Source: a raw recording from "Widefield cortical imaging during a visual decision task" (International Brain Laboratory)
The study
Head-fixed mice turn a wheel to report the side of a visual grating of varying contrast while calcium signals are imaged live across the dorsal cortex. The collection holds similar excerpts from several mice and sessions; none was chosen for what it shows, so it may be uneventful.

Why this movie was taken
It is one 40 s excerpt of a session (417 frames, about 0.1 s apart). Left panel: fluorescence under 470 nm light. Right panel: change from the excerpt's own mean (mid-grey none, white +6%, black -6%), not corrected for blood flow, so blood-related changes can mix with calcium. One contrast is used throughout, set for this movie. Scale, orientation, mouse line and indicator are not given. Grating onsets (side, contrast; outcome): 0.5 s (left 12.5%; reward 0.7 s), 3.6 (left 12.5%; error 4.0), 7.8 (left 6.25%; reward 16.8), 21.6 (left 25%; error 21.7), 25.3 (left 12.5%; reward 25.5), 29.7 (right 12.5%; reward 30.1), 32.7 (left 25%; reward 33.2), 35.9 (left 12.5%; reward 36.2), 39.7 (right 12.5%; error 40.2, after the end).

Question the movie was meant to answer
Does cortical fluorescence change over the excerpt, where and when, and is any change related to gratings, rewards or errors?

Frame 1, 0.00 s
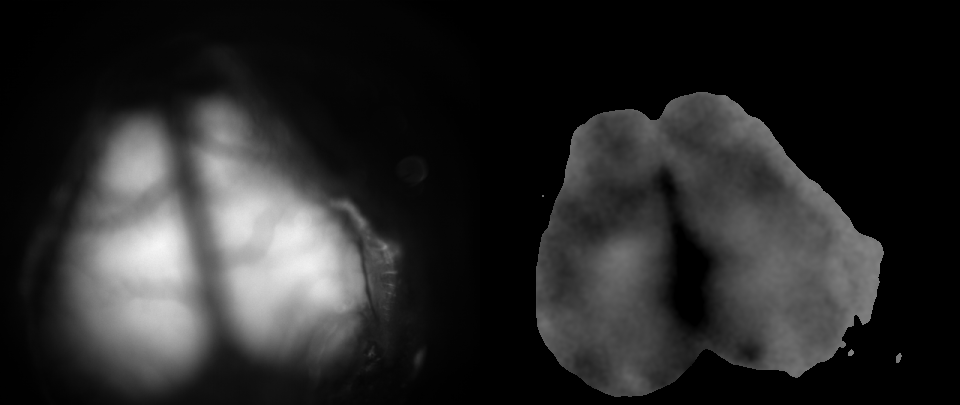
Two cortical hemispheres are being imaged through the skull or a window, separated by the dark superior sagittal sinus, where blood absorbs light. Orientation is not given, but the small rounded lobes and the wider, diverging opposite ends suggest that anterior is toward the narrow end. Excitatory neurons probably carry the calcium indicator: spiking and synaptic input raise calcium, and each pixel sums many cells and their neuropil. Active tissue also draws in blood, whose haemoglobin absorbs both excitation and emitted light about a second later, so without correction neural and vascular signals mix.

In this task, a grating should drive the visual cortex opposite its side, while wheel turning, licking and arousal typically engage sensorimotor areas in both hemispheres. The excerpt tests whether such responses stand out from ongoing activity.

Half a second before the first listed grating, most cortex already sits about 3% below its 40 s average, so this is a low state that the grating cannot have caused. It is uneven: one hemisphere has a patch nearer its mean behind a darker, more anterior band. The posterior sinus is lowest, about 8% below its mean, but the medial cortex beside it is also 4 to 5% below, so venous blood and reduced firing may both contribute. A single frame cannot separate these.

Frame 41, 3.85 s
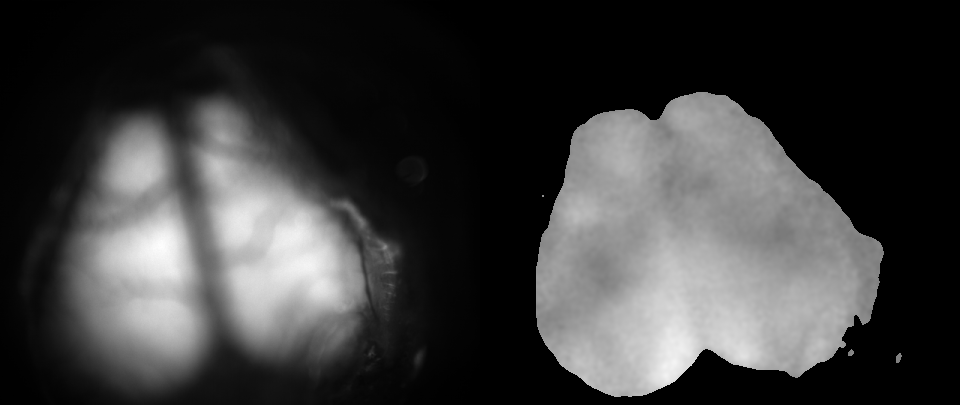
The cortex lifts as a whole after each of the first two gratings, on both sides, which fits trial-onset alerting or the start of a wheel turn better than vision. The low state first deepens to 0.38 s, when nearly all cortex is about 5 to 7% below its mean, then mostly clears by 0.67 s, within 0.2 s of the first grating. Frontolateral cortex and the anterior lobes brighten in both hemispheres from 0.87 s, about 0.2 s after reward, and peak near 1.45 s. This probably reflects motor and orofacial areas engaged by licking, although no licks are recorded here.

By 1.92 s that signal is weaker and more anterior, while medial cortex on both sides of the posterior sinus, probably retrosplenial, dips by about 4%. By 3.08 s matching patches, probably somatosensory, are dark in both hemispheres and retrosplenial cortex flickers up and down beside them.

After the second grating at 3.6 s the dark patches clear and all cortex rises together, exceeding its mean by 3.85 s, before the error. Both posterior hemispheres rise alike, so no one-sided visual response appears. Mice in this task must hold the wheel still for 0.4 to 0.7 s before each grating, which comes with a tone [PMC8137147], so stillness could explain the preceding low and the tone or movement the lift.

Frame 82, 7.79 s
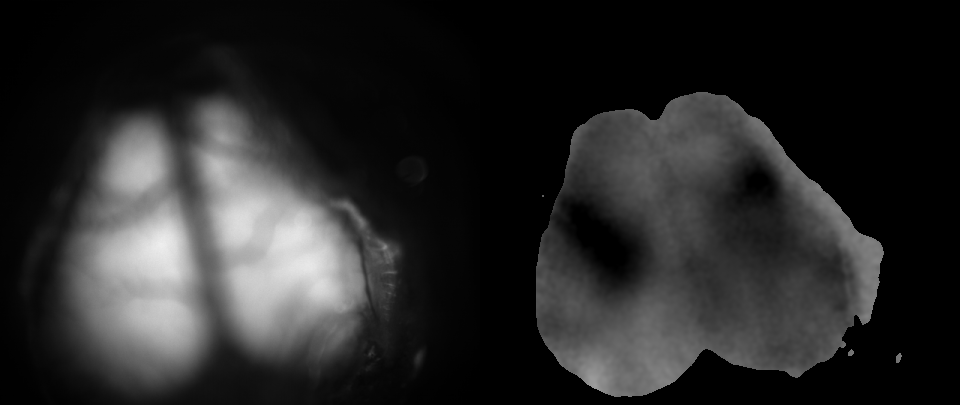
Frontolateral cortex in both hemispheres fires strongly around the error, then falls into a long trough. A compact frontolateral spot is already brightening at 3.85 to 3.94 s, just before the error at 4.0 s, and the patches peak at 4.52 s, about 10% and 7% above their means, with the small anterior lobes. The error sound therefore cannot have started the burst; the wheel turn that produced the error is likelier, with orofacial movement and arousal sustaining it. A similar rise followed the first reward, so reward itself is not required. The sinus flares briefly near 4.1 s, brightest where large veins join it, which is probably vascular.

By 5.19 s the patches have faded and retrosplenial cortex has dipped; by 5.77 s it rebounds to about 4% above its mean while the lateral patches turn dark. They stay dark to 7.79 s, when most cortex is low, and retrosplenial cortex dips again at 6.54 and 6.92 s. The dark cores overlap roughly half or more of the bright ones but lie slightly farther back, so delayed blood inflow may contribute alongside reduced firing as the mouse keeps still. The dark patches at 3.08 s may share this origin.

The third grating is only just appearing, so it cannot explain this low state, although the still wheel required before it might.

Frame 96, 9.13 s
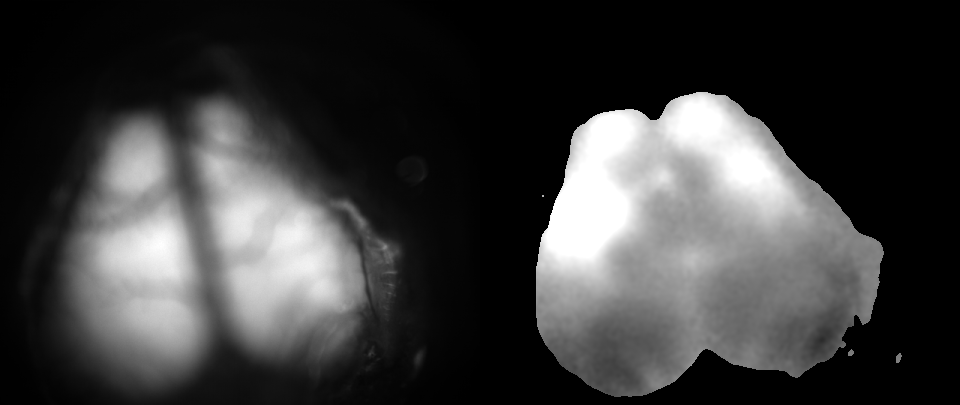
Frontolateral cortex fires again in both hemispheres, this time with neither reward nor error, since this trial's reward comes only at 16.8 s. Outcome is therefore not required, and licking, whisking or small wheel movements remain plausible drivers.

The sequence starts with a cortex-wide lift from the trough by 7.98 s, about 0.2 s after the grating. The first two gratings were followed by the same lift, so coincidence is becoming less likely. No choice is completed here, which favours alerting by trial onset (in this task marked by a tone [PMC8137147]) or a small, incomplete movement. Both posterior hemispheres rise alike, so no one-sided visual response appears. The lateral dark patches mostly vanish in this 0.2 s, too fast for blood to clear, so firing resumes there.

Retrosplenial cortex then dips to 5 to 6% below its mean at 8.37 s, in two matching patches beside the sinus, recovers, and dips again at 8.94 s while the burst is still rising. Because the sinus between the first pair stays brighter than they do, the drop is cortical; the thin dark line at 8.46 s follows the sinus itself and is probably vascular. Frontolateral patches emerge by 8.65 s, strengthen by 8.94 s and spread into the anterior lobes by 9.13 s, larger in one hemisphere, while posterior cortex partly recovers.

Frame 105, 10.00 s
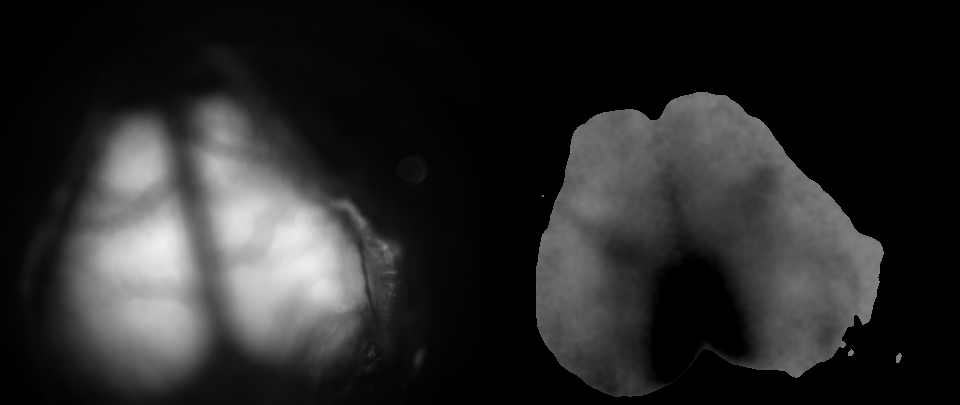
The frontolateral burst shuts down in both hemispheres, then posterior medial cortex, probably retrosplenial, drops sharply. The anterior lobes and frontolateral patches are still strong at 9.23 s, weaken by 9.42 s and have largely faded by 9.62 s. The larger patch lasts longest, so whatever engages it, perhaps a one-sided wheel or orofacial movement, ends gradually.

Retrosplenial cortex is near its mean at 9.71 s, darkens from its rear edge at 9.81 s and is about 8% below by 10.00 s on both sides of the sinus. Weaker dips followed the peaks near 1.45 and 4.52 s by 0.5 to 0.7 s, so a fall after a burst looks like a recurring sequence. The dips at 8.37 and 8.94 s came before and during this burst's rise, however, so a finished burst is not required. The abrupt 0.3 s fall favours a synchronous drop in firing over slow blood inflow, and vessels and window edges stay in register, so sideways brain movement is unlikely to be the cause.

Most other cortex slips below its mean too, with darker lateral spots in both hemispheres. No outcome occurs here, so neither reward nor error triggers this fall.

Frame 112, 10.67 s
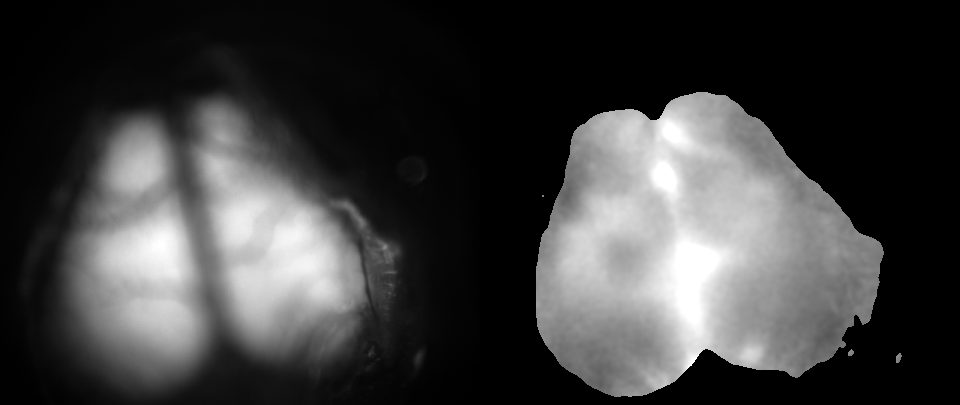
Retrosplenial cortex rebounds from its collapse and overshoots modestly, and midline-to-central cortex rises with it. The deep dip has mostly lifted by 10.10 s, recovery then slows, and from 10.48 s medial cortex on both sides brightens, reaching 3 to 4.5% above its mean by 10.67 s. This fits synchronized retrosplenial firing resuming after a pause, perhaps with rising arousal or movement. No grating or outcome falls here, so the swing is probably internally driven or linked to unrecorded behaviour.

The brightest signal, about 10% above its mean, lies on the sinus itself and in compact spots where large veins appear to join it. One of these spots was dark at 10.19 s. Because they sit on the vessels and swing further than the cortex beside them, they probably report blood leaving or refilling the sinus, perhaps as the mouse moves, and not frontal or retrosplenial firing. Lifting of the cortical dip within 0.1 s remains too fast for blood to clear from tissue, and the image stays in register, so brain movement is not a good explanation either.

Posterolateral and far frontolateral cortex stay near their means. A lateral patch in one hemisphere recovers last, still darker than its surroundings, suggesting that sensorimotor cortex lags the midline.

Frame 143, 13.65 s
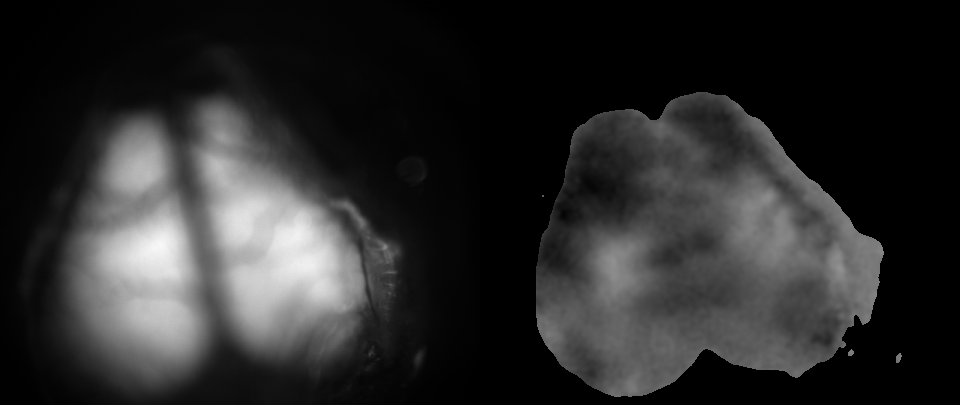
Sensorimotor cortex in both hemispheres fires in the largest event so far, supporting the lag behind the midline suggested at 10.67 s. The lateral spot that recovered last now lies within one of two matching patches, probably limb or trunk somatosensory cortex, that exceed 6% by 11.15 s. By 11.63 s activity covers most central and posterior cortex and extends forward along the midline. Far anterolateral cortex takes little part, unlike in the frontolateral bursts, so a different behaviour, perhaps a whole-body or limb movement with arousal, is likelier than licking. The burst starts over 3 s after the grating, without an outcome, and is bilateral, so neither vision nor reward readily explains it.

The wave is still broad at 12.12 s, then retreats to the two patches by 12.69 s. They shrink by 13.17 s, and by 13.65 s nearly all cortex is below its mean, the patches least so. Reduced firing probably combines with delayed blood inflow, but the deepest dimming is anterolateral, outside the burst's core, so local inflow alone cannot explain it.

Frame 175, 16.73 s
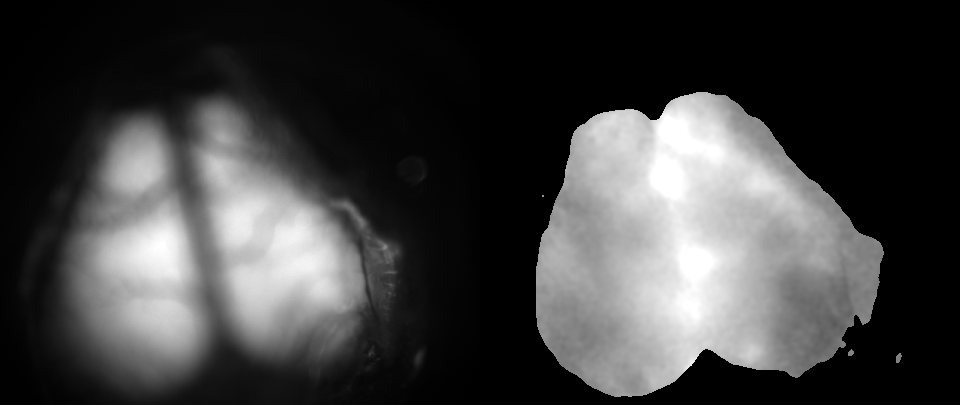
The cortex sinks through a series of deep, bilateral pauses, then activates broadly just before reward. Retrosplenial cortex collapses first, by 13.85 s, to about 9% below its mean while one limb or trunk patch is still fading. It drops again from 14.23 s, and by 14.4 to 14.5 s the low state joins the midline to lateral sensorimotor cortex on both sides, with retrosplenial cortex about 10% below its mean. It partly lifts by 14.71 s, a further wide collapse follows at 15.0 to 15.19 s, and that largely lifts by 15.67 s. Such fast swings suggest synchronized pauses in firing, perhaps during quiet, low arousal in this long unanswered trial. The lateral patches stay darker through 16.25 s, so lingering blood inflow after the large sensorimotor event may add to reduced firing there.

At 16.25 s paired posterior patches flanking the dark midline have recovered, and from 16.54 to 16.73 s nearly all cortex rises above its mean, retrosplenial cortex ahead of lateral cortex. This precedes the reward listed at 16.8 s, so the reward cannot have started it; the rewarded wheel movement, with rising arousal, is likelier. Compact spots where veins appear to join the sinus flare to 8 to 11% above their means, which is probably venous blood volume and exaggerates the midline signal.

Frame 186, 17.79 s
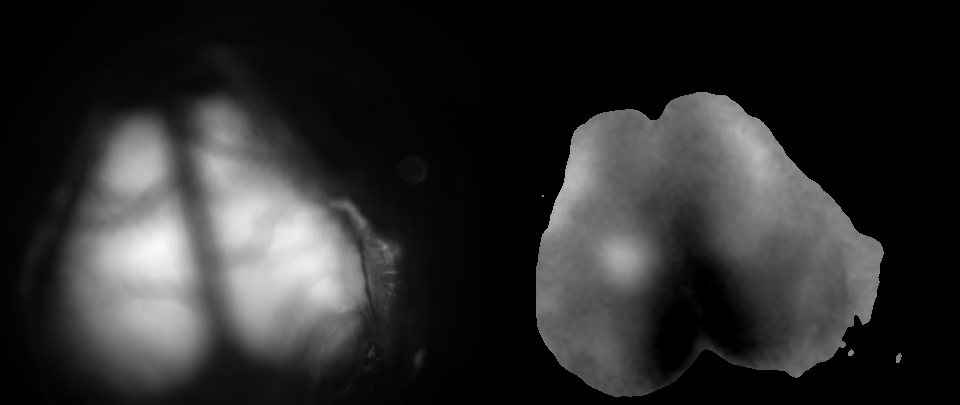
Frontolateral cortex fires again, first in one hemisphere by 16.83 s, within about 0.05 s of the listed reward, then strongly in both by 17.12 s. Licking could sustain this, but so early a start points to the wheel turn that earned the reward, and similar bursts occurred around an error and with no outcome. The hemispheres differ: in the later one, activity forms a band reaching back into central cortex, probably somatosensory. As the bursts fade, a compact spot persists there through 17.79 s, perhaps a limb area driven by a one-sided paw movement.

Retrosplenial cortex falls as before, but in steps: it dips to about 5% below its mean by 17.50 s, in two patches beside the sinus, partly recovers by 17.60 s, then drops to about 7% below on both sides by 17.79 s, about 0.6 s after the burst's peak. This strengthens the recurring sequence. Reversals this fast favour synchronized changes in firing over slow blood inflow, and the image stays in register, so brain movement is unlikely. The midline spots collapse within 0.1 s by 16.83 s; they lie where veins appear to join the sinus, so a quick change in venous pressure or volume could explain them where slow blood inflow could not.

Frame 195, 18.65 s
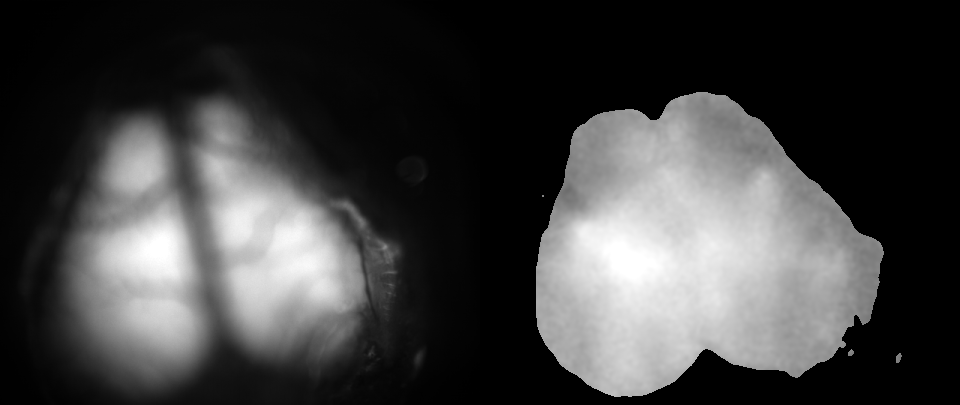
Retrosplenial cortex pulses out of its collapse, then sensorimotor cortex fires, repeating the midline-then-lateral order of 10 to 11 s. The midline dip is nearly gone by 17.88 s, returns on both sides of the sinus at 18.08 to 18.17 s, when it is again about 7% below its mean, mostly lifts by 18.27 s and overshoots by 18.37 s. With the dip at 17.50 s this makes three dips 0.3 to 0.4 s apart. Earlier retrosplenial dips came anywhere from 0.3 to 3 s apart, however, so this is more likely a cluster of irregular pauses than a true rhythm. Blood inflow is too slow for such reversals, and the image stays in register, so rhythmic brain movement is unlikely to mimic them.

The compact spot fades by 18.27 s, but its area becomes the core of the new activation, exceeding 6% by 18.65 s and spreading laterally in that hemisphere. The other hemisphere rises less, and the anterior lobes take little part. A one-sided limb movement within a general rise in arousal is a plausible cause. The reward came almost 2 s earlier and no grating falls here, so neither directly explains the rise.

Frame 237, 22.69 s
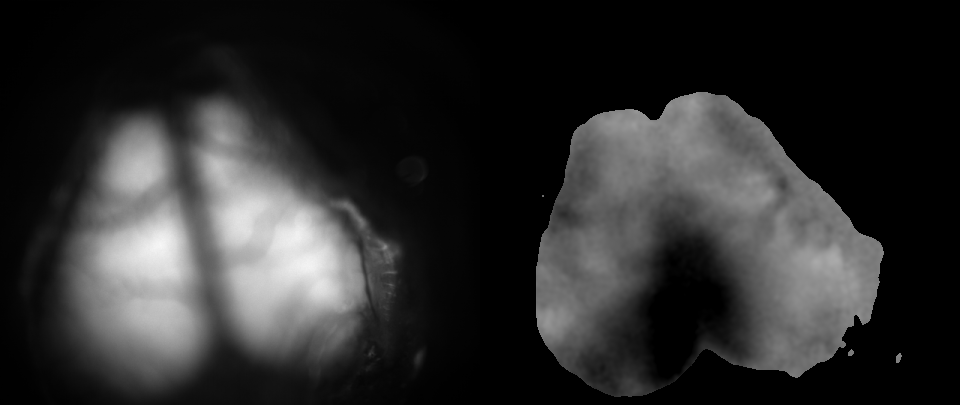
Sensorimotor cortex in both hemispheres sustains its activity, then posterior medial cortex collapses. By 19.33 s activity exceeds 6% across most central and posteromedial cortex, so the one-sided movement I suggested at 18.65 s was at most the start. By 20.00 s it has retreated to paired patches, probably limb or trunk somatosensory cortex, which remain strong through 22.31 s. Repeated body or limb effort is more plausible than a response to the earlier reward.

The whole cortex lifts again from 20.77 s and peaks near 21.15 s, before the 21.6 s grating, so vision cannot have started this. Unlike the first three trials, this one begins with the patches already about 10% above their means, and no lift follows its onset; the cortex declines instead. The error comes only 0.1 s after onset, too soon for a considered visual choice, suggesting an anticipatory wheel turn by a mouse that was already active. No one-sided visual response appears.

By 22.69 s the patches have fallen to about their mean, while retrosplenial cortex is about 7% below. This dip lies outside the patches, so blood drawn into them cannot explain it, and the image stays in register, so reduced firing is the likeliest cause. No strong frontolateral burst precedes it, so such a burst is not required for a retrosplenial collapse.

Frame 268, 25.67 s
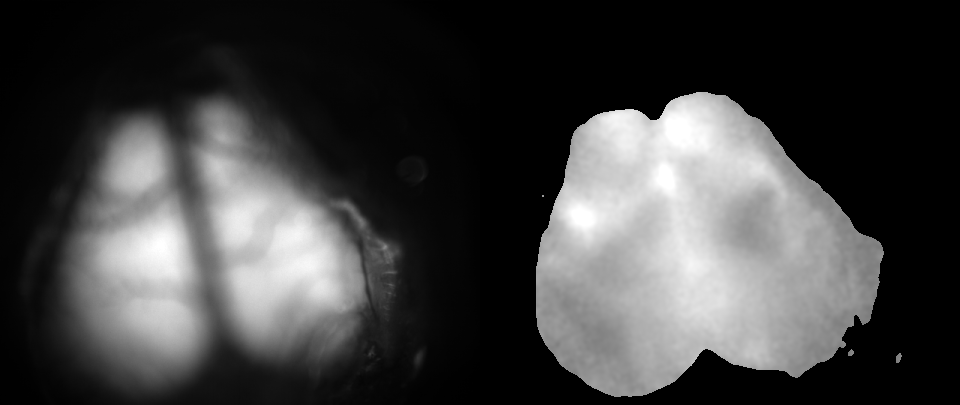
Low activity passes from retrosplenial to sensorimotor cortex on both sides, again midline first. The retrosplenial dip peaks at 22.69 s; by 23.0 to 23.17 s its rear part has largely lifted, while a band at least 6% below mean joins both lateral areas across the midline. By 23.65 s it has split into paired patches, which shrink by 24.23 s. A second collapse then joins retrosplenial cortex and both patches at 24.4 to 24.6 s and clears by 24.81 s, leaving only the patches through 25.19 s. These fast shifts suggest drops in firing. The slow remainder fits delayed blood inflow after the sustained sensorimotor activity, perhaps with the mouse keeping still.

Cortex flanking the posterior midline is slightly bright by 25.19 s, before the 25.3 s grating. The wider lift begins at 25.48 s, about 0.2 s after onset and together with the reward, and by 25.67 s almost all cortex exceeds its mean, most strongly in the anterior lobes and one compact frontolateral spot. Grating, wheel turn and reward fall too close together to separate, but both hemispheres rise together, as after the first three gratings, which fits movement, alerting and arousal better than vision. The anterior midline spot again flips from dark to bright; it lies on the sinus where a vein appears to join, so it is probably vascular.

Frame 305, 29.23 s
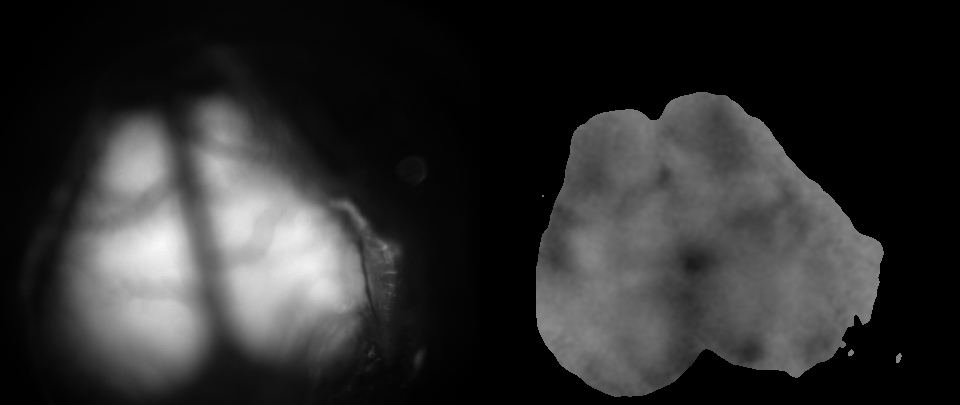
Sensorimotor cortex joins the broadest activation so far, again after a frontolateral burst. At 26.25 s, about 0.75 s after reward, frontolateral cortex and the anterior lobes peak in both hemispheres, about 16% and 9% above their means, probably with licking. By 26.83 s this has retreated to one hemisphere's lateral patch, perhaps a one-sided orofacial or paw movement. By 27.50 s almost all central and posterior cortex exceeds 6%, with the limb or trunk areas about 10% up, while anterolateral cortex takes less part.

Activity shrinks to the paired, probably limb or trunk, patches by 28.08 s. They fade unequally by 28.65 s and are still above their mean when retrosplenial cortex dips to about 5% below, at 29.13 s. By 29.23 s the patches have gone too and nearly all cortex is below its mean, so low activity again starts at the midline, before the next grating.

The bursts near 9 and 17 s also preceded sensorimotor events, with or without reward, but those at 1.45 and 4.52 s did not. A behavioural sequence, perhaps licking then body movement with arousal, fits better than a fixed cortical relay. Retrosplenial cortex never falls below its mean between the two phases, so the usual dip after a burst does not occur here.

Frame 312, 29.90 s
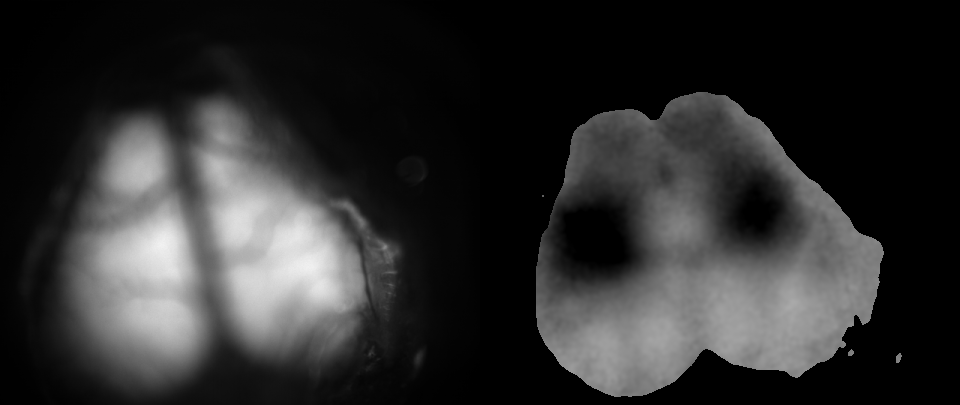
Sensorimotor cortex on both sides abruptly falls silent, then starts to recover. After a faint dimming from 29.33 s, unequal between hemispheres, paired patches, probably limb or trunk somatosensory cortex, plunge at least 6% below their mean between 29.42 and 29.62 s. By 29.71 s they are largest and joined by a dark bridge across the midline, which clears by 29.81 s; the patches have shrunk by 29.90 s. The low activity again follows a posterior midline low, at 29.23 s.

Such a fast, reversible, symmetric drop fits a synchronized pause in firing, perhaps with inhibition; blood is too slow, and brain movement would not readily produce matching, confined patches. The fall precedes the 29.7 s grating, so vision did not cause it. This task usually requires a still wheel before each grating, so quiescence may contribute, but a similar collapse at 15.19 s had no grating nearby.

Posterior cortex brightens on both sides by 29.90 s, without a clear one-sided visual response. Onset-related alerting or a spontaneous end to the pause could explain the recovery.

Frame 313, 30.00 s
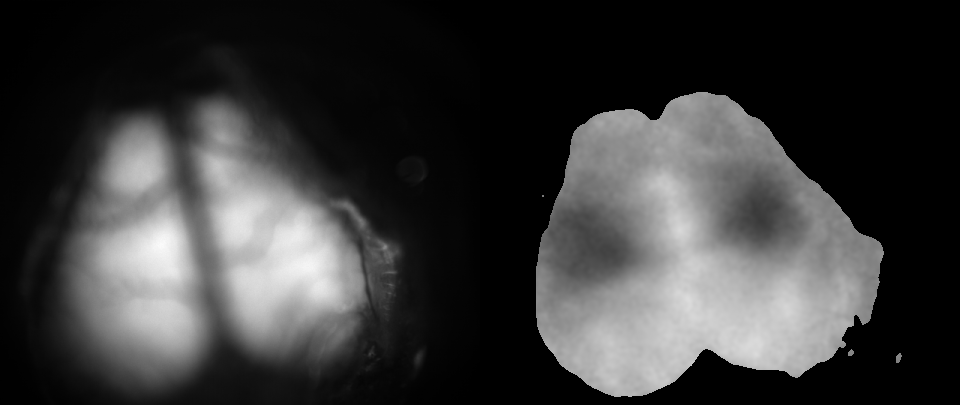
The whole dorsal cortex lifts together as sensorimotor cortex comes out of its pause. Within 0.1 s the paired patches, probably limb or trunk somatosensory cortex, rise from at least 6% below their mean to roughly 3 to 4% below, while the anterior lobes climb from below their mean to about it or slightly above. So rapid a return favours resumed firing over clearing blood, and the patches' residual darkness shows that they again recover last.

Retrosplenial and posterior cortex are furthest ahead, 3 to 4% above their means, joined by a bright strip along the sinus. A compact anterior midline spot again reverses from dark; it lies where a vein appears to join the sinus, so venous blood probably adds to that strip.

The lift comes 0.3 s after the grating but 0.1 s before reward, which therefore cannot have caused it. Both hemispheres take part, so it does not look like a visual response. Similar lifts followed all but one of the earlier gratings, so trial onset is a real marker here. In other mice steering a wheel, widespread bilateral activity appears 150 to 200 ms after a grating only when a movement follows [PMC8324299], so the start of the rewarded wheel turn, with alerting and arousal, is the likeliest cause.

